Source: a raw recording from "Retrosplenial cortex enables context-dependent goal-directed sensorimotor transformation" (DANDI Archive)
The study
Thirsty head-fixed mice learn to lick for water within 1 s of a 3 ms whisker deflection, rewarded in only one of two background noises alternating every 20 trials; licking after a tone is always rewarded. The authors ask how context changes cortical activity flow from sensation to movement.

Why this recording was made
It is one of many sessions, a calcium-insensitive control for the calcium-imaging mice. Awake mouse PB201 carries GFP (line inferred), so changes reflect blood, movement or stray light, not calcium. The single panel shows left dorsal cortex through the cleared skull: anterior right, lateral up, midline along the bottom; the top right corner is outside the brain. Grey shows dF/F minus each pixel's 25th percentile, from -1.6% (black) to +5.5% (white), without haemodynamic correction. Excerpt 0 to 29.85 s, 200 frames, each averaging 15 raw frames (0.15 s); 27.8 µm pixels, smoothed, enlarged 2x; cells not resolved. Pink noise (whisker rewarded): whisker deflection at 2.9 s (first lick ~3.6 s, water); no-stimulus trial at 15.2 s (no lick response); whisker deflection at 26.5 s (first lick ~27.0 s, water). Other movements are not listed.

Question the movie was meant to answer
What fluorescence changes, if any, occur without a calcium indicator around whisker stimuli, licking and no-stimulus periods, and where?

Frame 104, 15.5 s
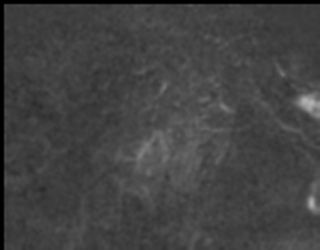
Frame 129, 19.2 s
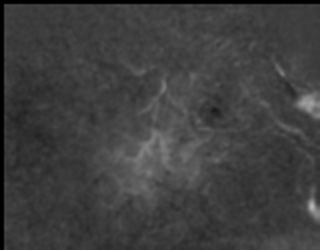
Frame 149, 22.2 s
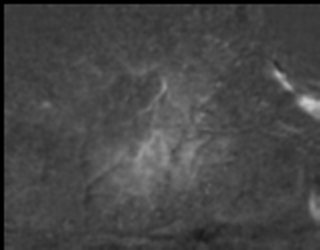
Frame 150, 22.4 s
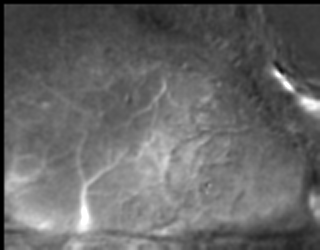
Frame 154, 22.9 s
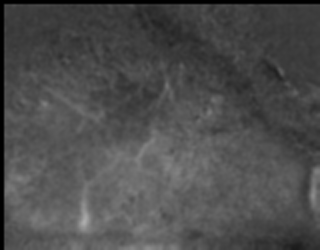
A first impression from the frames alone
One arterial territory swings both ways: it is the lowest-blood patch at rest and the core of the surge after movement. Frames: between 13.5 and 22.1 s a branching tree and the tissue around it are brighter than the rest of cortex. At 23.9 to 24.6 s dark branches and then a dark patch fill largely the same territory, and in the close-ups part of the bright branch at 22.1 s appears to become a dark branch at 23.9 s. The cores of the surges at 11.7, 24.6 and 28.9 s, and the late remnant of the first surge, overlap this patch. Known: haemoglobin absorbs GFP light, so narrow arteries brighten and wide ones dim. Inference: one strongly vasomotor territory, perhaps limb or trunk cortex, is constricted during stillness and dilates after displacement. A regression built on a cortex-wide blood signal would then undercorrect here. Displacement relief at 23.9 s could mimic part of the vessel flip.

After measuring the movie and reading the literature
One patch's blood signal swings most after movement
In mice with a calcium-blind green label, a patch of central cortex darkens most after movement along branches that brighten during stillness, but much of its apparent 'lowest blood at rest' comes from how the picture's zero was set.

What cannot be tested comes first. There is no raw fluorescence, vessel diameter, reflectance, body video or somatotopic map, so absolute resting blood, artery identity and the limb/trunk label stay unproven. One test came out against the title: every pixel is zeroed at its own 25th percentile, and dark episodes fill over a quarter of the clip. A patch that dips deeply lowers its own zero and then looks bright when still. A synthetic clip in which all cortex rests equally, with only the real dips kept, reproduces the quiet map at r = 0.95 and about half its brightness. Much of 'swings both ways' counts one swing twice.

In this GFP control mouse brightness cannot report calcium; blood absorbs the light, so darkening most simply means more blood (established knowledge). The first reader saw a branching tree bright during stillness and the same territory dark after movement. That is there: the masks overlap in 4 of 4 dips (Dice 0.67-0.81). Using a template immune to the zero, the slope of each pixel in stillness, the branches reverse sign in 11 of 11 dips across four movies and three mice, with r = -0.12 to -0.61, aligned within one camera pixel. Relief contaminates the upper branch at 23.6-24 s but does not account for low-motion dips.

The same slope map also predicts where the later or earlier dip is deep: 10 of 11 dips exceed spatially matched surrogates (r = 0.42-0.89, p < 0.05 uncorrected), and one in PB194 does not (r = 0.19, p = 0.22). Removing onset brightening, noise and smooth position leaves it positive in all, down to 0.25. Yet steady brightening through stillness holds only in the main movie; elsewhere the drift reverses. So this is slow fluctuation with a shared map, not a proven constricted state of rest. PB194's swing is also more lateral and anterior.

The best account is a sensorimotor territory with high vascular gain. Dilation and constriction are inferred. Optical gain or late recovery remain open. Display percentile, 0.15 s averaging and the 30 s excerpt cannot create a slope map, but the percentile does create much of the bright resting patch, and the short excerpt cannot separate rest from recovery.

The source paper uses GFP mice as negative controls in Figure 3-figure supplement 1; passages found do not discuss blood. The nearest known result is PMC7556878: arteries in forelimb/hindlimb cortex dilate more with locomotion than neighbours. PMC12119086 shows regionally uneven blood signals in GFP. What is left as new is only the map correspondence in four excerpts. The regression warning holds in absolute residual, not as a fraction of signal. This is mainly a caution about percentile baselines.

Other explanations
1. Display zero alone makes the resting patch. Probability 0.95 that it contributes strongly, 0.15 that it is everything. For: equal-rest synthetic, r = 0.95, half the amplitude. Against: slope-based tests cannot be produced by a constant offset.

2. Displacement relief makes the branch reversal. 0.1. For: bright/dark doublets on the upper branch at f158-161; best upper shift of up to 2 display pixels. Against: reversal in low-relief frames (f77-81, f194-197) and in three mice.

3. Optical gain (skull clarity, GFP brightness) scales any blood change. 0.2. For: one gain map would give both slope and swing. Against: correlation survives controls for noise and smooth position, and the onset-brightening map does not match the swing map (r = -0.46 to 0.70). Not excluded without raw F.

4. Quiet brightening is late recovery from earlier surges or ordinary spontaneous fluctuation, not a stillness state. 0.6, compatible with the best explanation. For: drift is not steady in 3 of 4 movies.

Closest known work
Nearest: PMC7556878 (opened, passages): awake head-fixed mice; states that pial arteries in forelimb/hindlimb S1 dilate substantially more during locomotion than those just outside (citing Gao et al. 2015), and that basal and evoked diameter are under local neural control. Same: regionally selective arterial swing. Differs: two-photon diameter, locomotion. Left as new: only the pixel-map correspondence between drift in stillness and surge depth, in widefield GFP.

PMC12119086 (opened, passages): GFP two-photon and widefield; fluorescence changes at locomotion onset, spatially heterogeneous occlusion; blood vessel measures explain over 80% of variance of apparent GFP changes. Same: contrast mechanism and heterogeneity. Differs: V1 and ACC, no central territory.

PMC11931294 (opened, passages): locomotion lowers HbT in draining veins before pial vessels rise. Relevant to onset brightening, not to this patch.

PMC11023696 (search abstract only): vasomotion from vessel shadow in fluorescence. PMC7758068 (search abstract only): arteriole diameter and blood volume follow sleep and arousal.

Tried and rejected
Corrected from my first draft: in checks some dips used reference frames inside the quiet window (main d3, repeat-session d4, PB200 d2), which inflates the correlation; a check repeats all with disjoint frames (main d3 falls 0.71 to 0.59, repeat-session last dip 0.68 in a check to 0.51). The strong vessel anticorrelations in a check (-0.57 to -0.88) used mean quiet brightness, which shares the percentile coupling; a check replaces them. A late-minus-early template was noisier (r0 between -0.08 and -0.35 for dips, and +0.23 for upper Y at f168-170; a check, repeat-session f194-198 lower V -0.05). Removing three fast-motion components changed little, but upper Y stayed weak (-0.10 to -0.28) and positive at f168-170 (+0.31). Quiet slow SD predicts swing poorly in the main movie (r 0.05-0.60). PB194 gave r 0.71/0.55 with late-minus-early windows but 0.42/0.19 with a fitted slope. 'A global regression undercorrects here': residual SD 0.60 vs median 0.40 and 0.58 vs 0.34, but the residual fraction is no worse (0.57 vs 0.60; 0.45 vs 0.56). Windows hand chosen; p values uncorrected. Some dips are clipped at black (2-8% of pixels, border included).

